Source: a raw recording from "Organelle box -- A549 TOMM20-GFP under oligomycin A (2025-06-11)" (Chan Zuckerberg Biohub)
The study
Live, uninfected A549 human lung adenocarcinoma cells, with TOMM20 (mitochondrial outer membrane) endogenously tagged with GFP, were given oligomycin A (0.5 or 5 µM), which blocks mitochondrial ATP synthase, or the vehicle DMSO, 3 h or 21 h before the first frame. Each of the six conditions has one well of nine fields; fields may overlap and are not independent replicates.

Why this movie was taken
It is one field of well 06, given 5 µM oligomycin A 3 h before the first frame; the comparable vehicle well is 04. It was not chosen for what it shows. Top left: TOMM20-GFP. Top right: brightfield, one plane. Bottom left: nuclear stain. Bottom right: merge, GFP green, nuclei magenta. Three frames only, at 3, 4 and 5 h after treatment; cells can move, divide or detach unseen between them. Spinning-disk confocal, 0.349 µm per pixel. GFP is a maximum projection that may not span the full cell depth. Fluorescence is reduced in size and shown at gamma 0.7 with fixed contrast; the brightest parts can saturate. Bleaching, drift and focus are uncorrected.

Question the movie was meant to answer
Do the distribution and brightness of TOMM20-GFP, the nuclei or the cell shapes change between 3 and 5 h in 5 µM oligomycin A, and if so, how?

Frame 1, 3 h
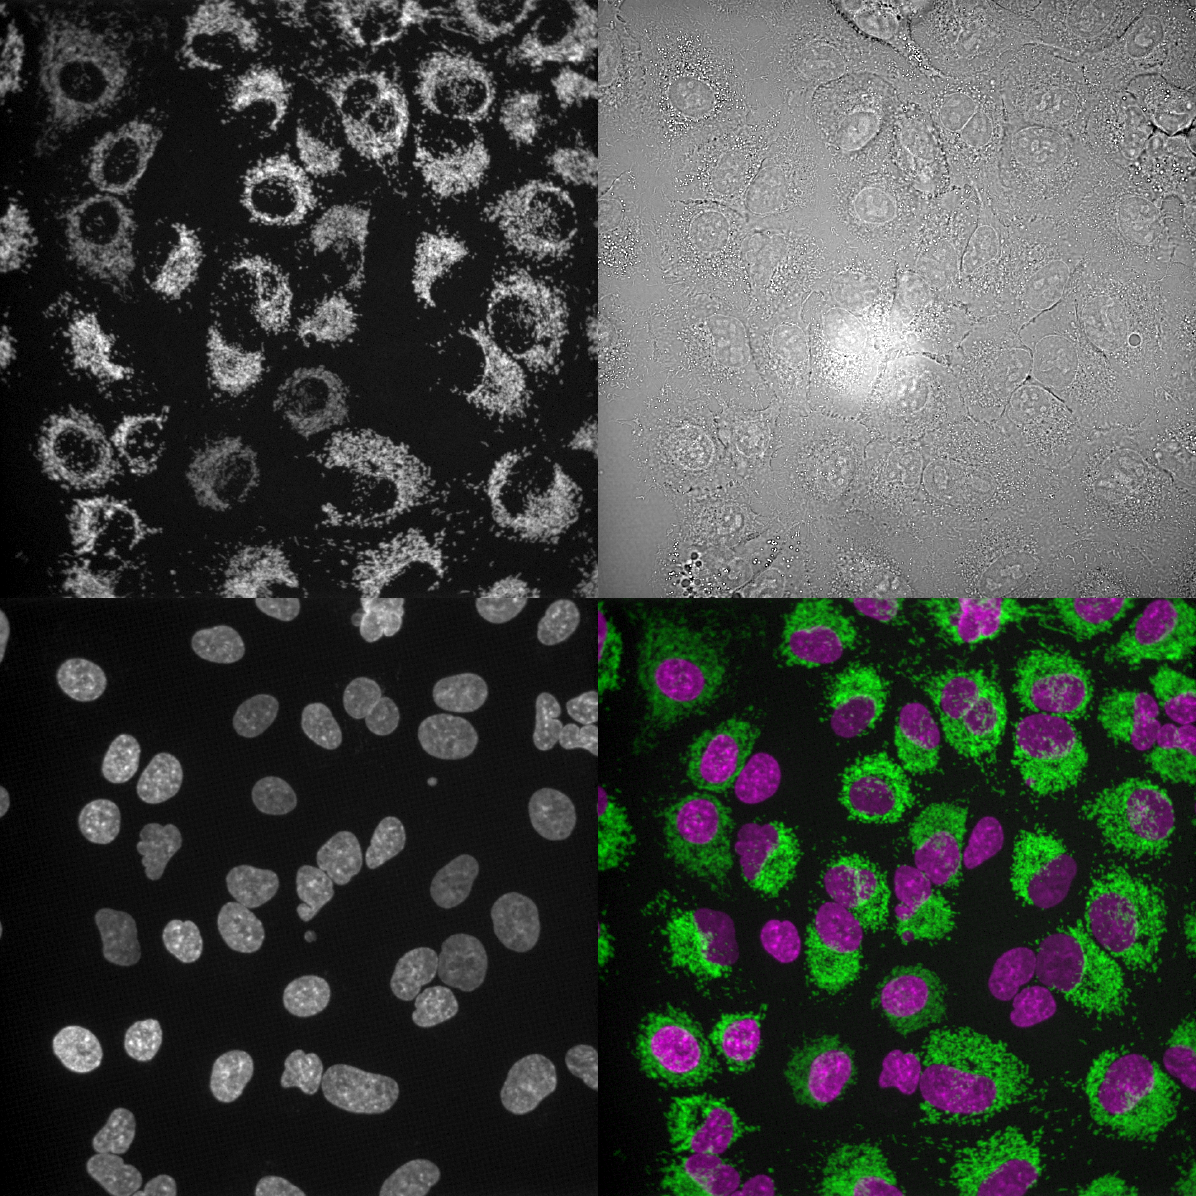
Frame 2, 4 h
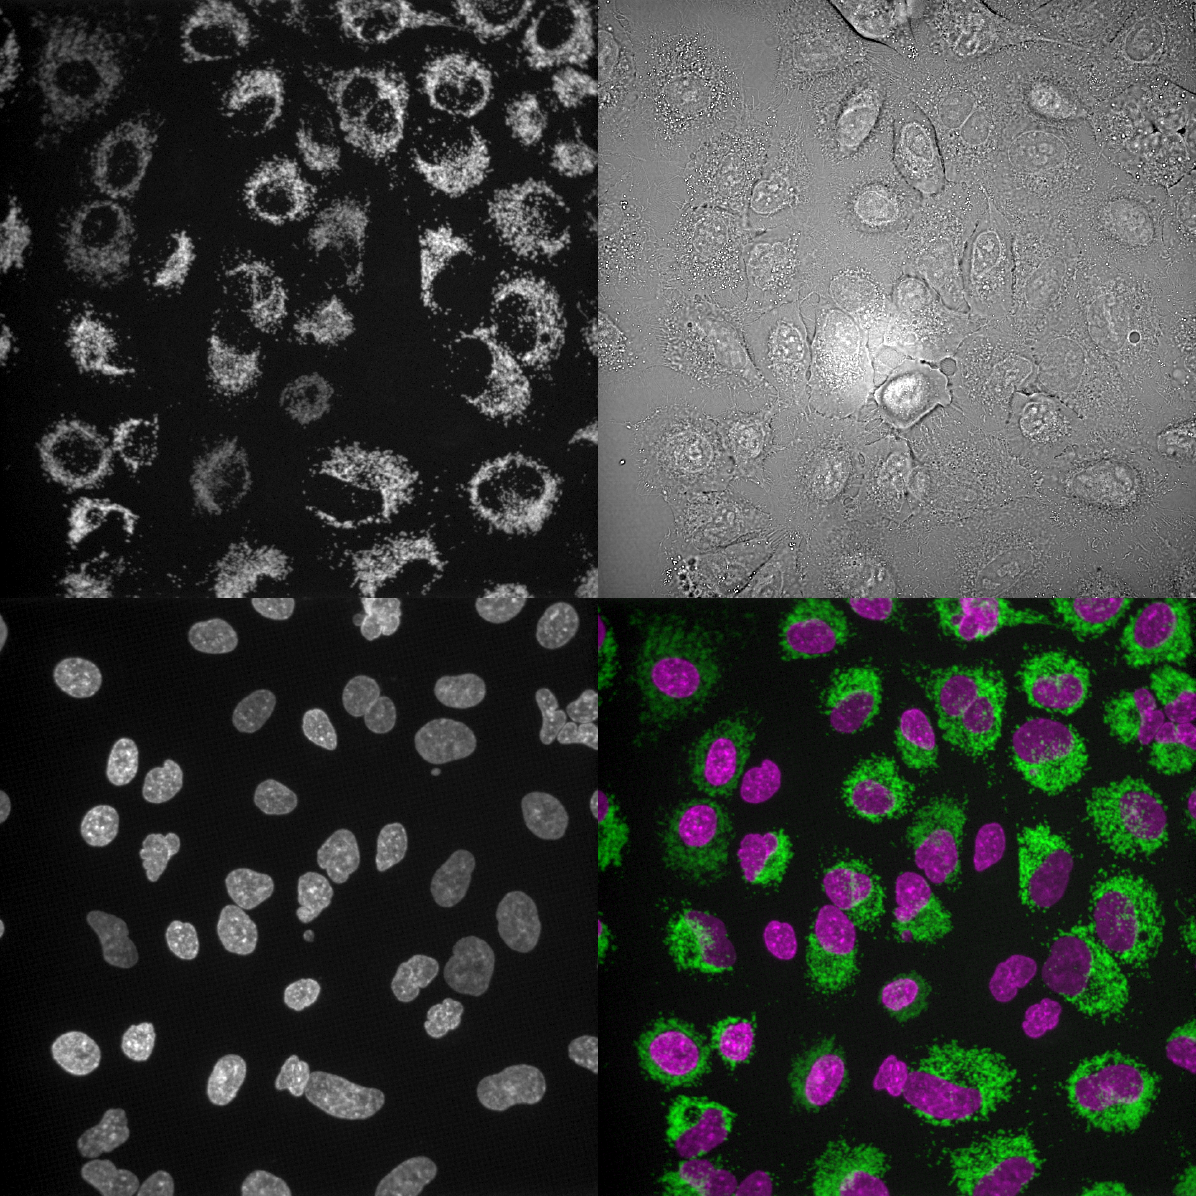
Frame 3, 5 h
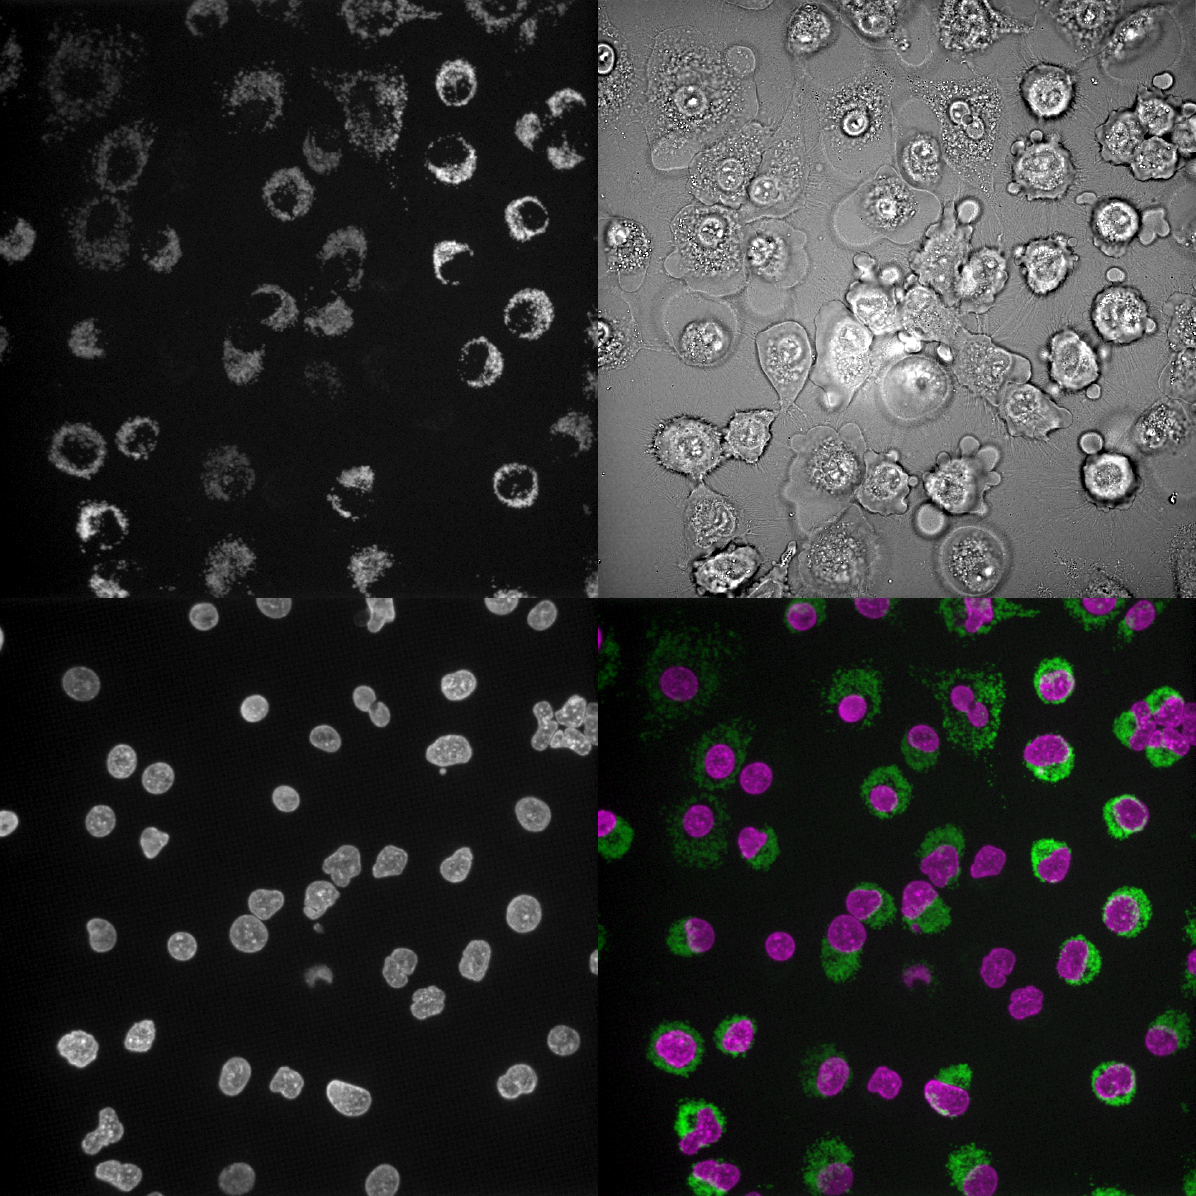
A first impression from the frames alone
Contraction against ballooning may read out which cells still had ATP for myosin. At 5 h contracted cells are rough bodies with several small round blebs, while ballooned cells carry one or a few broad, smooth, clear lobes and stay spread. Actomyosin contraction and bleb retraction need ATP, whereas passive membrane lifting does not. A possible reading is that contracted cells could still run their cortex when stress arrived, while ballooned cells could not and simply took in water. Cell-to-cell differences in glycolytic reserve would then choose the form of injury. ATP was not measured, and rigor-like contraction after ATP loss is an alternative.

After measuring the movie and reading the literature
Shrunken and ballooned dying cells: energy link untested
After two hours of filming in a high dose of a mitochondrial poison, some lung cancer cells had shrunk and grown small knobs while others had swollen clear bubbles, but energy was never measured and three cells that shrank early later swelled or burst, so the two shapes are not fixed alternatives and cannot yet be read as an energy gauge.

The ATP reading cannot be tested in this movie: it needs an ATP sensor, faster brightfield and glucose or myosin manipulation. What can be checked is the picture, and it is real. By 5 h in 5 µM oligomycin A some A549 cells are compact and rough with small round blebs; others have broad, smooth, clear lobes. At 4 h almost all were flat.

In the main field 10 contracted cells kept TOMM20-GFP peaks at 0.90 of 3 h and 13 ballooned cells at 0.36 (p=0.0001); integrated signal differs less, 0.46 against 0.31. The maximum projection, bleaching and packing of mitochondria by contraction could produce part of this GFP gap, but not the two outlines, which come from a single brightfield plane; lobes outside that plane may be missed. The GFP contrast repeats in 002002 (p=0.0002) and not significantly in 000001 (p=0.19). Field 002000 is mostly contracted.

Are these alternative fates? Not strictly. All 3 of 3 sharply contracted non-mitotic tracked cells at 4 h, one in main and two in 002002, were ballooned or lysed at 5 h. But 35 of 38 scored ballooned cells were not seen sharply contracted, partly retracted cells in 000001 and 002000 remained contracted, and ballooned cells in main kept a wide mitochondrial footprint (0.76 against 0.42, p=0.03; not in the other two fields). So conversion happens; it is not shown to be the usual route, and hourly frames cannot show it.

Vehicle cells also contract, about 13-15 by eye, with nuclei at 0.63 of starting area and no broad lobes. Contraction alone therefore does not identify oligomycin survivors; the shared stress may be light or stage conditions (inference). This also fits the ATP idea, since vehicle cells presumably have ATP. Against it, 0.5 µM, normally enough to block the synthase, gave no lobes among 26 nuclei and little change. With one well per condition, dose, off-target and well effects cannot be separated. Spatial grouping (p=0.02) leaves local conditions open.

No paper accompanies the data. ATP loss giving membrane detachment and blebs (PMC3513597), and glycolytic ATP governing apoptosis against necrosis (PMC4979437), are in print; only this descriptive case is new. My best account, one shared injury at different stages or severities, is about 45% likely; the ATP choice as first proposed about 20%.

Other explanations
1) First reader's reading: residual ATP gives contraction, ATP loss gives passive ballooning (about 20%). For: broad lobes only in 5 µM, while DMSO cells, presumably with ATP, contract, as it predicts; wide footprint of ballooned cells in main; ATP depletion weakens membrane-cortex attachment. Against: 3 of 3 early contracted cells later ballooned or lysed, although ATP could have run out afterwards; 0.5 µM, normally enough to block the synthase (established knowledge), gave no lobes among 26 nuclei; A549 in glucose usually make enough glycolytic ATP (established knowledge). ATP and glucose not measured.
2) Local differences in light dose, medium or timing (about 20%). For: spatial grouping; GFP retention v y +0.39 in main, +0.65 in 000001, -0.54 in DMSO. Against: direction differs and no gradient in 002000, 002002 or 0.5 µM. GFP-dim v bright nuclear shrinkage 0.54 v 0.62, p=0.47, only 4 dim cells.
3) Cell size, cycle or adhesion (about 8%): larger nuclei in contracted cells in main only.
4) Off-target, solvent or well effects of 5 µM; rigor after ATP loss (about 7%; rigor does not readily explain DMSO contraction).

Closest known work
Nearest opened: PMC3513597 (passages), a review: ATP depletion disrupts the cytoskeleton, lowers the force holding the membrane by >95%, and oncotic blebbing and rupture follow. Same: passive blebs/swelling from energy failure. Differs: azide/anoxia, other cells, no contracted v ballooned contrast in one field. PMC4979437 (passages): says the decision between apoptosis and necrosis is set by ATP and thus glycolysis, and that apoptosis ends in secondary necrosis for lack of ATP. Same: glycolytic ATP choosing or timing the form of death. Differs: other stimuli and cells, no contraction read-out. Abstract only: PMC3758302 (neurons stiffen before bleb damage), PMC9001718 (apoptosis v necrosis by H2O2 dose and NAD+), PMC6255871 (oligomycin in glycolytic glioma cells), PMC8718804 (blue-light phototoxicity). Left as new: only the descriptive mixture in A549 with 5 µM oligomycin.

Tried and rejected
GFP-sensitised phototoxicity: 4 dim cells, no difference. Fixed illumination pattern: gradients differ in direction or are absent. Starting GFP: no difference in three fields. Starting nuclear size: main only. Nuclear shrinkage 3-4 h: null in all three, though the same measure finds the 5 h difference in 002002 (0.73 v 0.50, p=0.0002). Brightfield contrast and GFP footprint at 4 h as signs of prior contraction in ballooned cells: not consistent. That contrast measure missed contracted cells 32 in main and 14 in 002002 (it flagged 15), so its nulls are weak. Mitotic or rounded cells excluded (cell 6 in 000001, cell 10 and the left-edge cell in 002002). Merged labels 11 and 42 in main dropped. My first draft called the sequence likelier at 60% and said 0.5 µM showed neither form; both were too strong. 21 h wells not opened.

